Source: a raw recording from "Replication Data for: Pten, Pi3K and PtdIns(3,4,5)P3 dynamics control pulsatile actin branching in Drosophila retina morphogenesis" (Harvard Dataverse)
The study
Live confocal imaging of the Drosophila retina (pupal is inferred; exact age not recorded). Wild-type eyes are compared with pten3, Pi3K21B and Rac1 Rac2 mutant eyes, Rac1 overexpression and Pi3K-CAAX clones. Pi3K makes the lipid PIP3 and Pten removes it.

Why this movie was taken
It is one of several wild-type recordings, apparently a control for the mutant eyes. Grey is alpha-Catenin::Venus, marking adherens junctions. The view is face-on; each ommatidium has four cone cells inside two primary pigment cells, surrounded by lattice cells and bristles. Single panel, 60 frames 59.9 s apart, 0 to 58.9 min; these are acquisition frames 50-109, so time 0 is not the start of imaging. No stimulus is recorded. The record gives 0.116 µm per pixel, which may not hold for this downscaled copy; there is no scale bar. Stacks were z-aligned, smoothed, projected, drift-corrected (black margins are padding) and passed through Stack Correction, which may alter brightness over time. The eye is curved and the imaged slab thin, so dark edges, changes in visible area and fading can reflect focus drift or bleaching.

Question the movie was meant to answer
How do cell outlines and contacts in a wild-type retina behave over about an hour, and does this differ between cell types?

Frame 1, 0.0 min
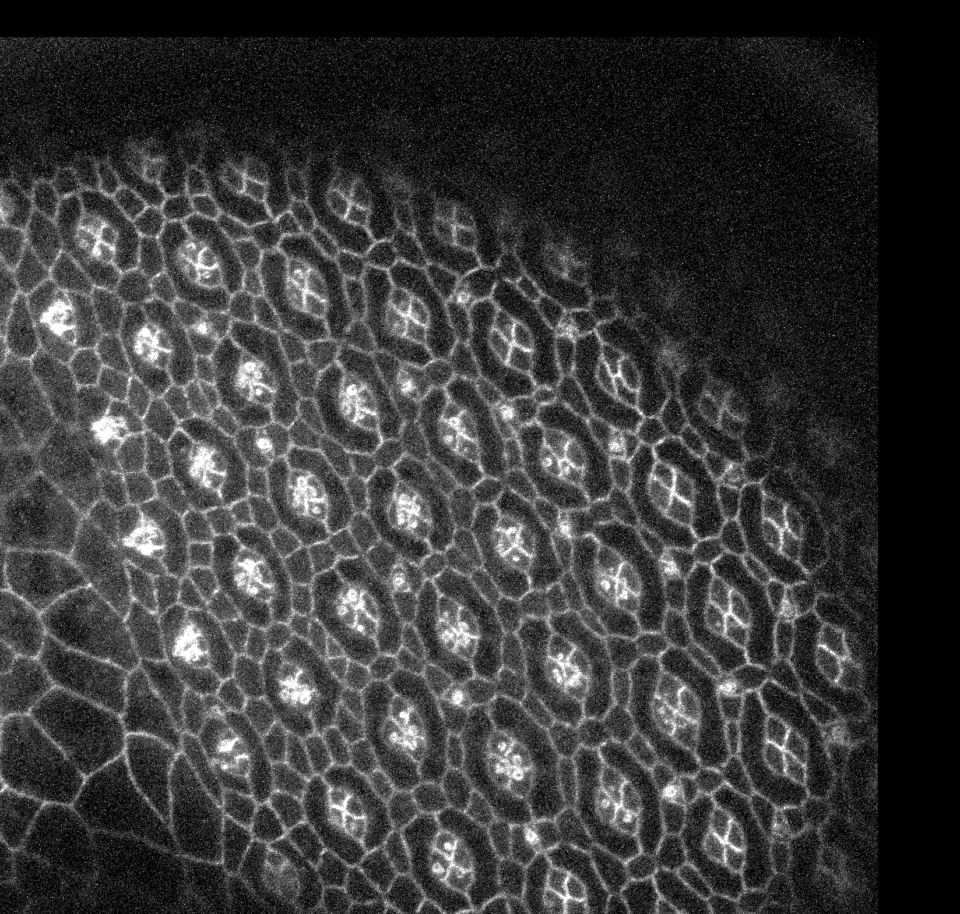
The fly retina is an epithelium of repeating ommatidia whose cells hold their shapes by balancing adhesion, actomyosin contraction and actin-driven expansion at their junctions. Alpha-Catenin couples the E-cadherin–beta-catenin complex to F-actin, so the Venus signal traces the contacts where those forces act. In other work, myosin II shortens such contacts, while Rac-driven branched actin lengthens them. PIP3, made by Pi3K and removed by Pten, can recruit Rac activators, which is presumably why those genes are tested. This wild-type recording sets the baseline: how much contacts fluctuate unprovoked, and in which cells.

The tissue is already well patterned. Two crescent-shaped primary pigment cells enclose each cone-cell quartet, whose junctions form a cross in the ommatidia farther from the large-celled border. Small lattice cells fill the spaces between, with compact, bright bristle groups among them. In places the lattice is more than one cell wide and its cells are irregular polygons, so refinement is probably incomplete, especially near that border. The large polygonal cells beyond it are probably non-retinal epithelium.

Bright clumps and small rings within many cone-cell groups may be photoreceptor junctions lying below, included by projection through a curved eye. One frame cannot show which contacts are moving.

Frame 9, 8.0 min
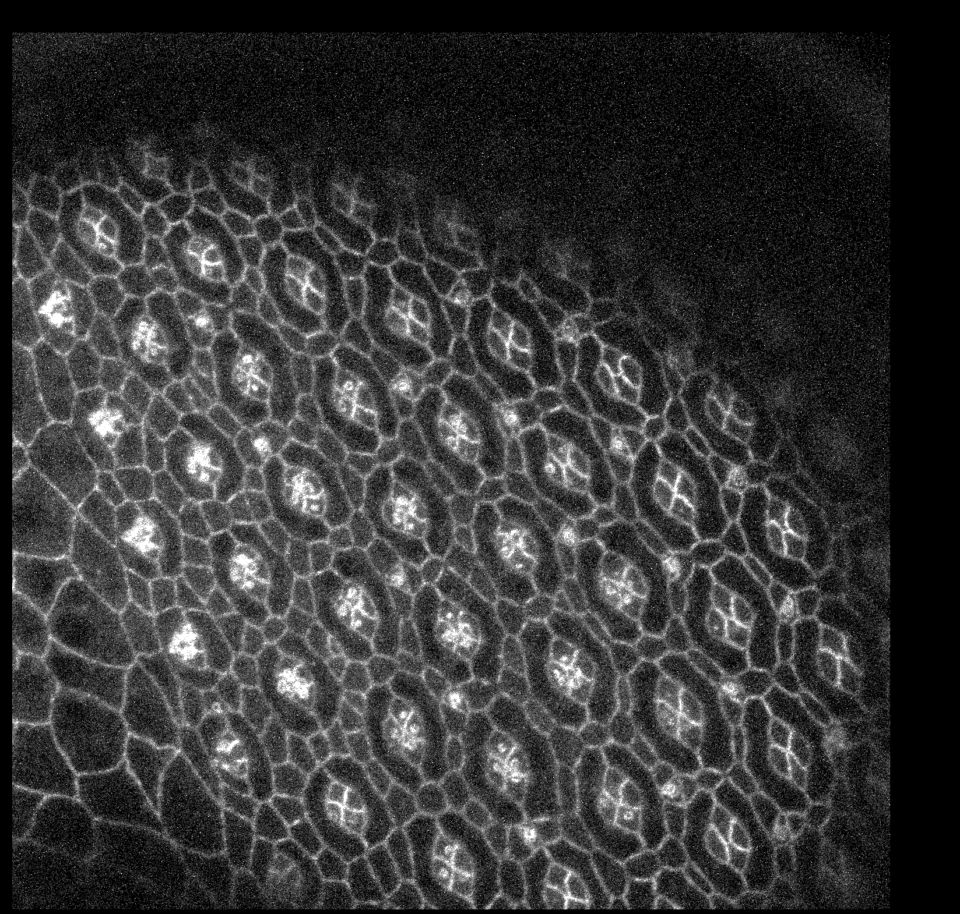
The retina keeps its architecture while individual lattice cells shrink at the surface. In a two-cell-wide stretch between ommatidia near the large-celled border, a triangular lattice cell loses about half its apical area in 8 minutes. Where several ommatidia meet farther in, a small four-sided lattice cell loses about a third of its area. In a retina whose lattice is still too wide, such cells are candidates for removal, although shape fluctuation could look the same this early. Competing myosin contraction and Rac-driven actin expansion could drive the changes, but neither is imaged here. Primary pigment cells still enclose each cone-cell quartet as paired crescents, and no cell has yet gone.

A second change is probably optical. In several ommatidia near the curved far edge, the clumps and rings fade and the cone-cell cross sharpens, while the outermost ommatidia dim and some large border cells gain crisper outlines. An apical shift of the imaged slab would explain all three, and it supports the idea that the rings are deeper photoreceptor junctions. The cone cells therefore need not have remodelled, and the border cells need not have assembled new junctions.

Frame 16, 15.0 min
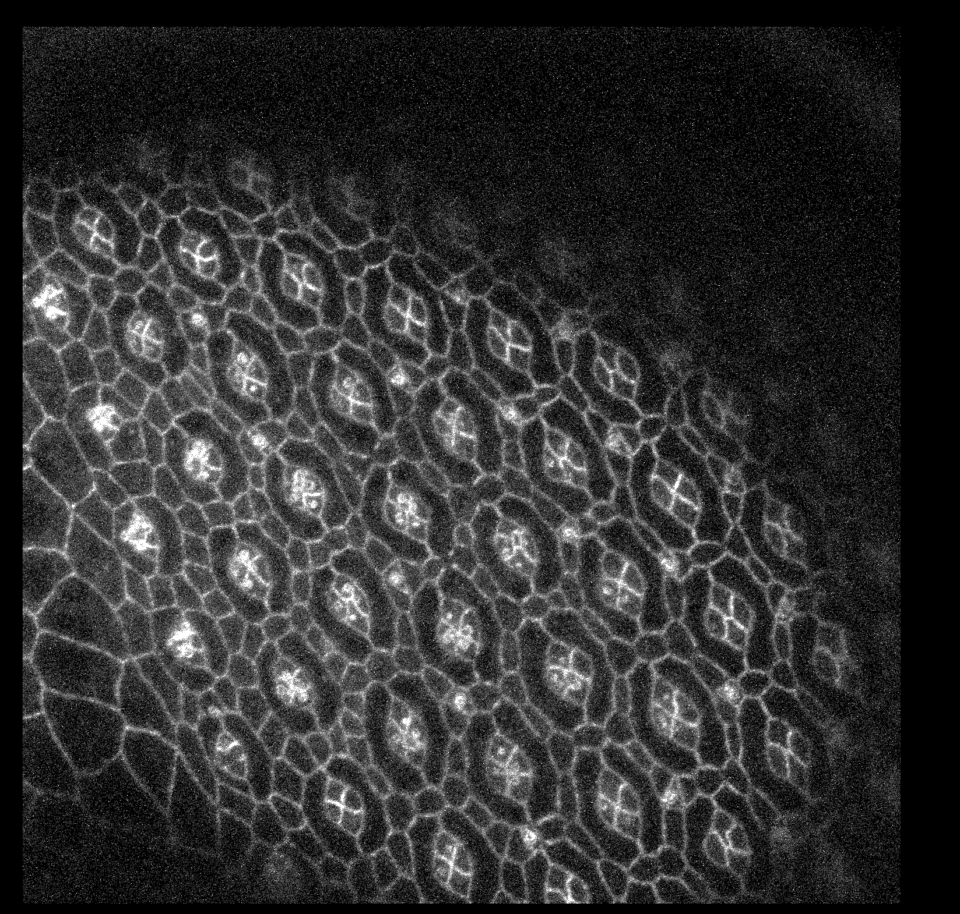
The retina begins to remove a lattice cell. The triangular cell in the crowded stretch near the border keeps shrinking from 8 minutes, and by about 14 to 15 minutes its outline has collapsed to a small bright smudge between its neighbours. This fits the apical loss by which the fly retina prunes surplus lattice cells (PMC2895643), although no death marker is imaged and the cell body cannot be followed below the surface. Near a bristle group, the contact between two other lattice cells shortens until four cells almost meet at a point at 15 minutes, the usual first step of a neighbour exchange. Primary pigment cells keep smoother outer contours.

Contacts of a small wedge-shaped border cell buckle and straighten, bent at 9 and 14 minutes and straighter at 12 and 15. A slack contact under shifting pulls would do this, though motion during stack acquisition could add to it.

Between 14 and 15 minutes, an ommatidium near the far edge goes abruptly from clumped signal to a clear cone-cell cross, while the outermost ommatidia and the lowest border cells dim. Cone cells are unlikely to rebuild junctions that fast; a further apical step of the imaged slab fits better, making those cells drop out of view rather than lose adhesion.

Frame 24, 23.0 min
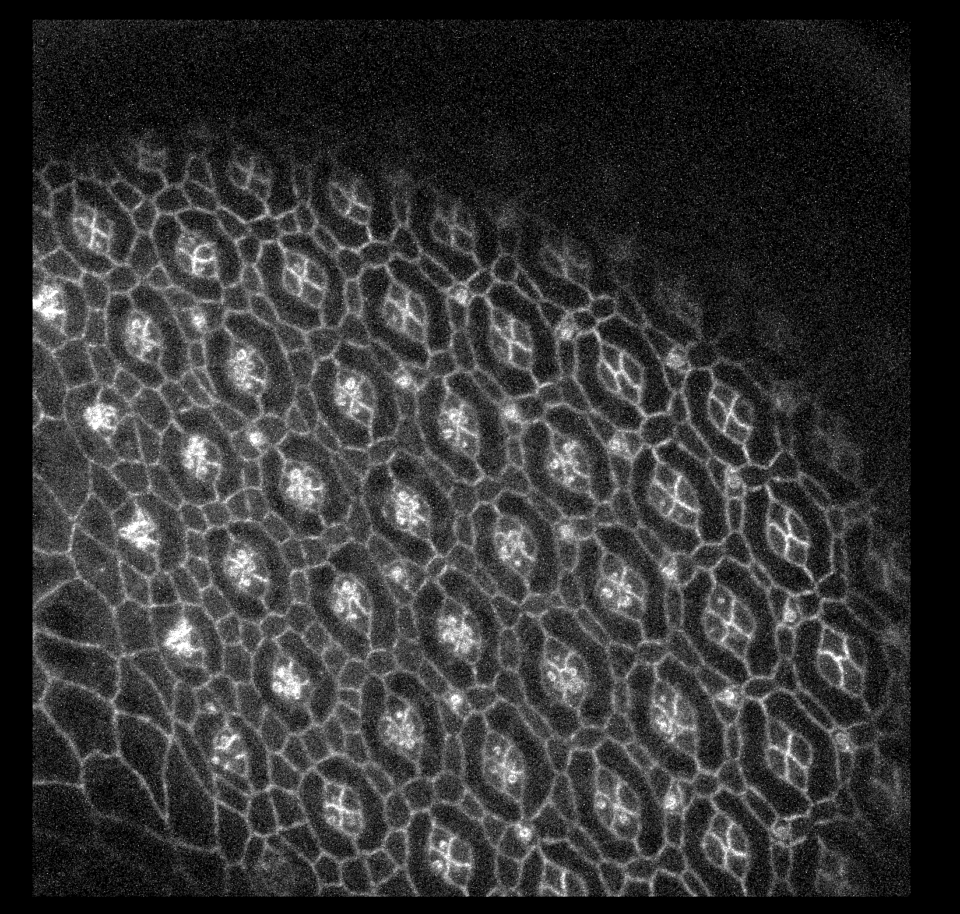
The lattice completes its first visible cell loss. By about 18 to 19 minutes the two neighbours of the vanished triangular cell meet end to end across its site, leaving only a diffuse alpha-Catenin haze, so the gap is sealed as the apex goes. The two lattice cells whose contact had shrunk near a bristle group now separate: from about 20 minutes the cell above them reaches the primary pigment cell below, which is a neighbour exchange. In a row of side-by-side strips between ommatidia, the strip next to a primary pigment cell narrows quickly after 19 to 20 minutes. Primary pigment cells keep enclosing the cone cells with smooth outer contours.

The large border cells also change shape: cells that were rounded at 15 to 16 minutes look flatter by 19 to 20, and by 22 to 23 several contacts are wavy or kinked. Uneven tension, probably from actomyosin, could do this.

Between 15 and 16 minutes the outermost ommatidia reappear with clear crosses, while clumps and rings strengthen in more central quartets. Such a fast, reciprocal change fits a basal return of the imaged slab. It supports the earlier reading that the outer cells had not lost adhesion, and that the rings are deeper photoreceptor junctions rather than cone-cell remodelling.

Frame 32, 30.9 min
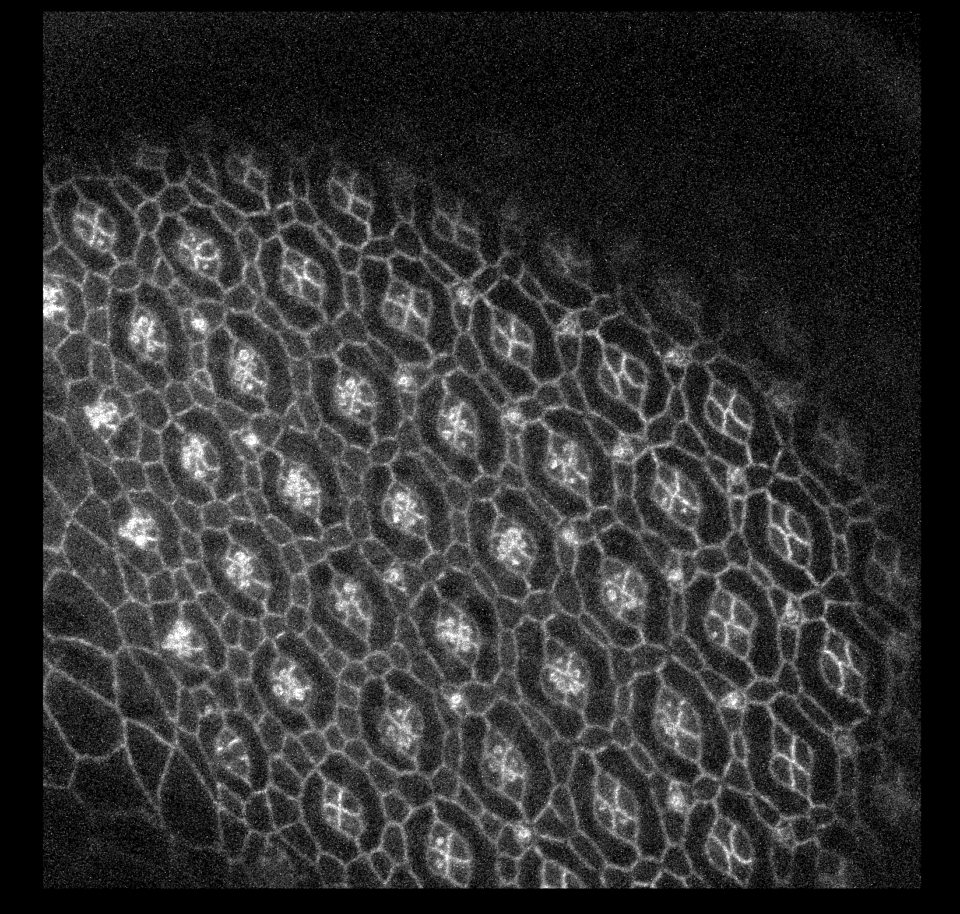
The lattice is actively rearranging. The small four-sided cell where several ommatidia meet shrinks from 23 minutes and has no closed outline by about 26 to 27, leaving a patch of diffuse alpha-Catenin between its neighbours to 30.9; this is a second apical loss. In the row of strips near a bristle group, the strip beside a primary pigment cell draws in its lower tip between about 24 and 26 minutes and becomes a small triangle, with less than half the apical area it had at 19 minutes. The middle strip then broadens and takes over contact with that primary pigment cell, so neighbours have changed. The triangle persists to 30.9 minutes. Shortening of one contact and growth of another is the classic exchange, probably powered by myosin and branched actin, which are not imaged.

The large border cells change shape reversibly: a broad cell is rounded at 24 minutes, flatter at 27 to 29.9, and rounded again at 30.9. Fluctuating tension could do this, but so could movement through the thin imaged slab.

Cone-cell quartets keep their arrangement. A few show more cross and less clumped signal at 30.9 minutes as the outermost ommatidia dim, probably a small apical focus shift.

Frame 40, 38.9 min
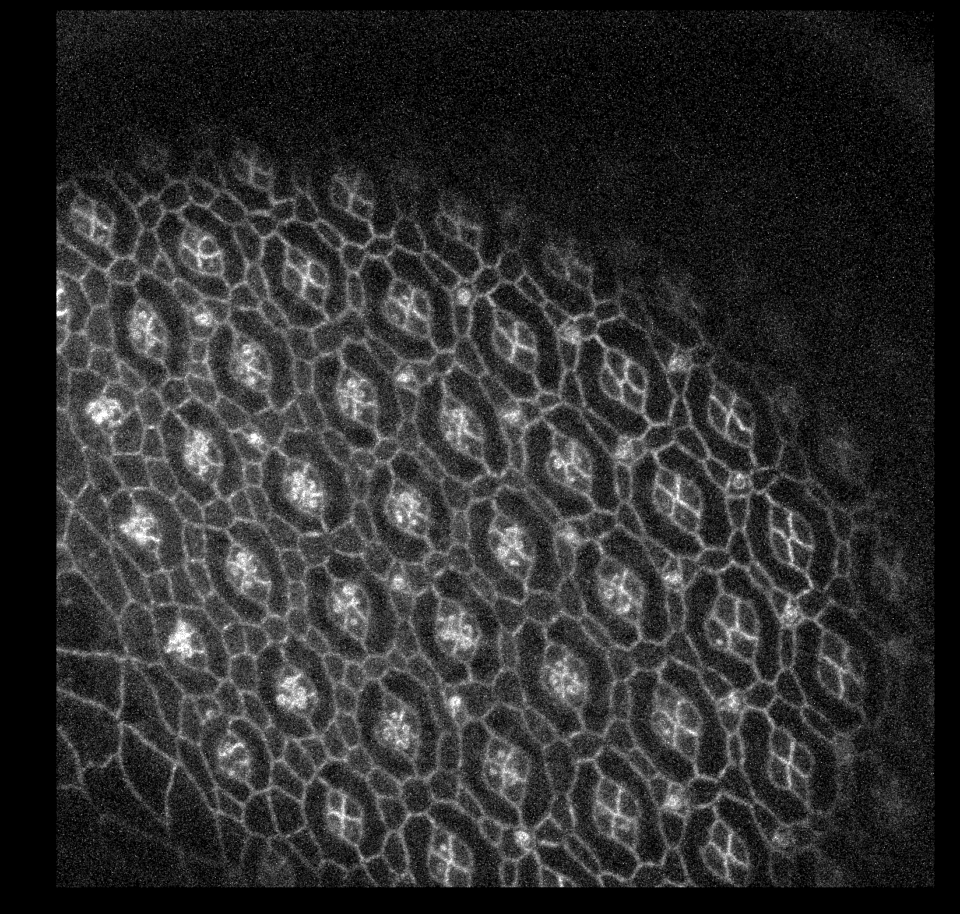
The lattice completes a rearrangement from side by side to end to end. The small triangular cell near the bristle group slides between the two facing primary pigment cells by about 34 to 35 minutes, which separates the middle cell from the cell above it. It then widens, so it is being inserted into a file rather than eliminated. This is how the retina thins its lattice without losing a cell: in other work, lattice cells reorganise until each touches at least two primary pigment cells (PMC2895643). At the second loss site, the neighbours share a clear contact by about 35 to 36 minutes, so the opening there has sealed. Primary pigment cells remain smooth, enclosing crescents, and cone-cell quartets hold their arrangement, so the changing neighbours are lattice cells.

A broad border cell is rounded at 30.9 and 31.9 minutes, and by 33.9 its upper contact is long and shallow. The edge of the imaged field now cuts this cell, however, so its whole shape can no longer be judged.

Clumps soften in some quartets and one far-edge cross becomes clearer, probably from a small apical focus shift or the movie's gradual fading.

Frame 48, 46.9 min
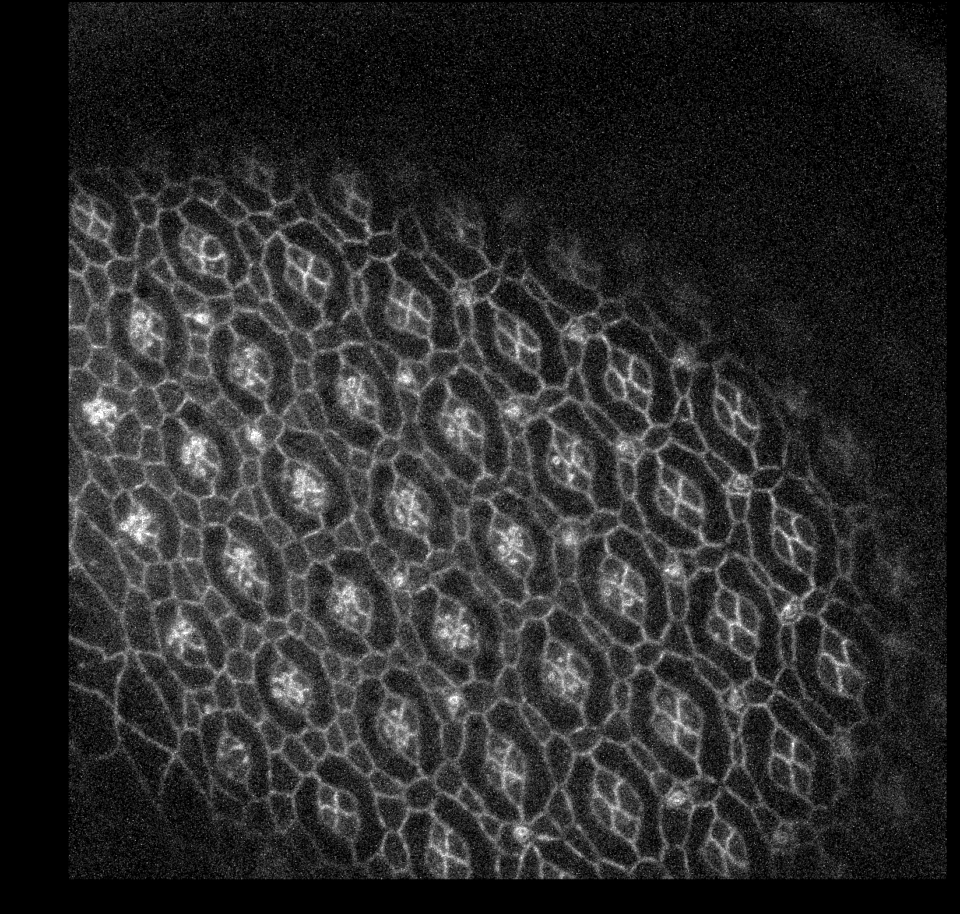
The lattice consolidates its new arrangement. The lattice cell that moved into the file near the bristle group regrows to nearly twice its smallest apical area by about 43 to 44 minutes, and now sits end to end with its neighbours between two primary pigment cells. A small apical outline here therefore need not mean imminent elimination. Near another bristle group, the exchange of the wedge-shaped lattice cell starts to reverse: the upper cell's contact with the primary pigment cell shrinks until four cells nearly meet at a point at 45.9 to 46.9 minutes. At the two sites where cells were lost, none has reappeared. Primary pigment cells stay smooth, and the cone cells away from the border keep their crosses.

Between 45.9 and 46.9 minutes, the clump in a quartet beside the border shrinks and dims, as do the lowest border cells. The outermost ommatidia at the far edge do not dim with them, so a local tilt or sinking at the border fits better than a shift of the whole slab or junction disassembly.

One quartet near the far edge has a persistent ring beside its cross. It is probably the rounded outline of one cone cell: bright, bowed contacts with other cone cells on one side and a fainter border with the primary pigment cell on the other.

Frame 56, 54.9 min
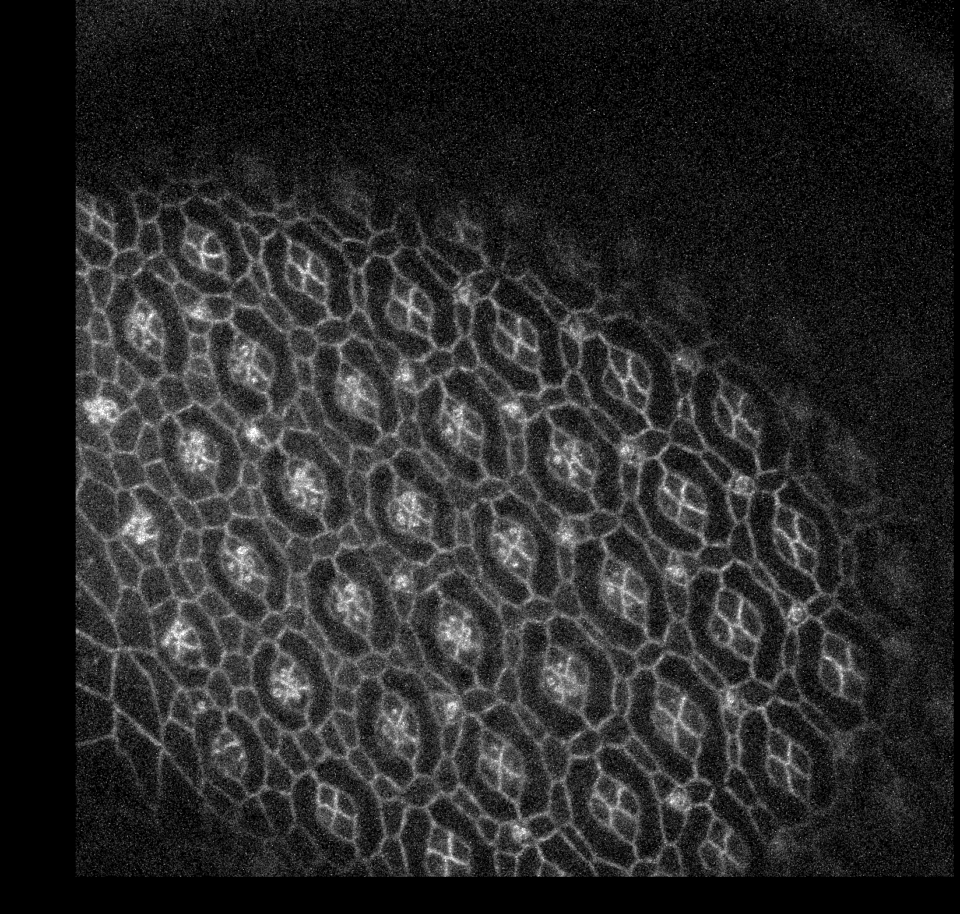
The lattice is undoing one neighbour exchange while most other contacts hold. Near a bristle group, the wedge-shaped lattice cell and the cell it had parted from stay drawn up to a four-cell point from 46.9 minutes and appear to touch again by about 54 to 55. Contact swaps in this tissue can thus reverse, as expected when shortening and lengthening forces compete without fixing the result; neither force is imaged. I can follow no new cell loss. Among the large border cells, contacts that were wavy at 46.9 minutes run straighter by 54.9, as expected if slack junctions are pulled taut again, though a shift of the imaged slab could contribute. Primary pigment cells keep enclosing the cone cells, their borders angled slightly where lattice contacts meet them.

In the far-edge quartet, the rounded cone-cell outline stays in place beside the cross; its outer side, facing the primary pigment cell, is fainter and harder to see than its bowed cone-cell contacts. The fine clumped signal there fades and the outermost ommatidia dim, so an apical focus shift is likely, and nothing suggests that this quartet rearranges.

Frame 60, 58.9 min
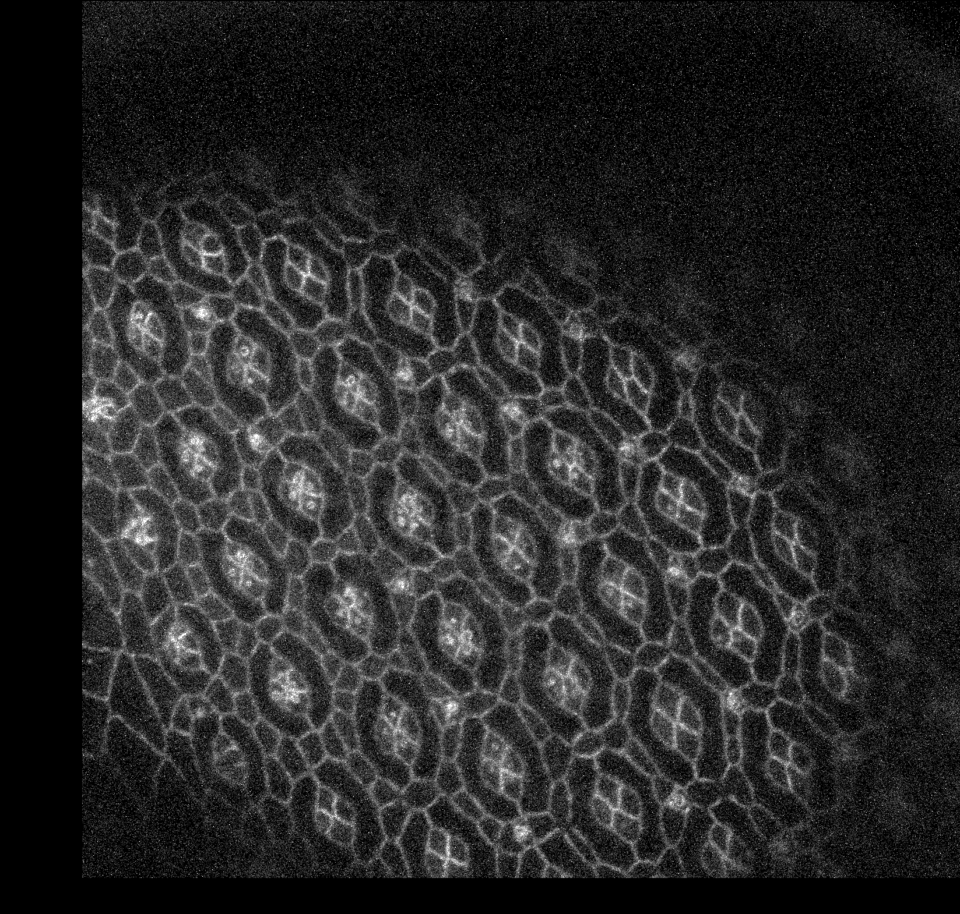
The wedge-shaped lattice cell near a bristle group now shares a clear contact again with the neighbour it had left, so that exchange has fully reversed by 58 to 58.9 minutes. Elsewhere the hour has left a lasting change: the lattice ends two cells poorer at the sites where small apices vanished, and one former row of side-by-side cells remains end to end. Primary pigment cells stay smooth around the cone cells, and the cone-cell quartets I can resolve keep their arrangement. The retina therefore remodels chiefly through its lattice cells, as expected if competing contraction and expansion let contacts swap while pruning removes surplus cells, though neither force nor any death marker was imaged.

In several quartets the clumps give way to clearer cone-cell contacts and small, separate rings, while the lowest border cells and a border quartet dim. This again fits an apical focus shift better than junction loss.

The rounded cone-cell outline in the far-edge quartet looks like a complete ring at 58.9 minutes. It sharpens as the deeper clumps weaken, which places it at the level of the cone-cell junctions.

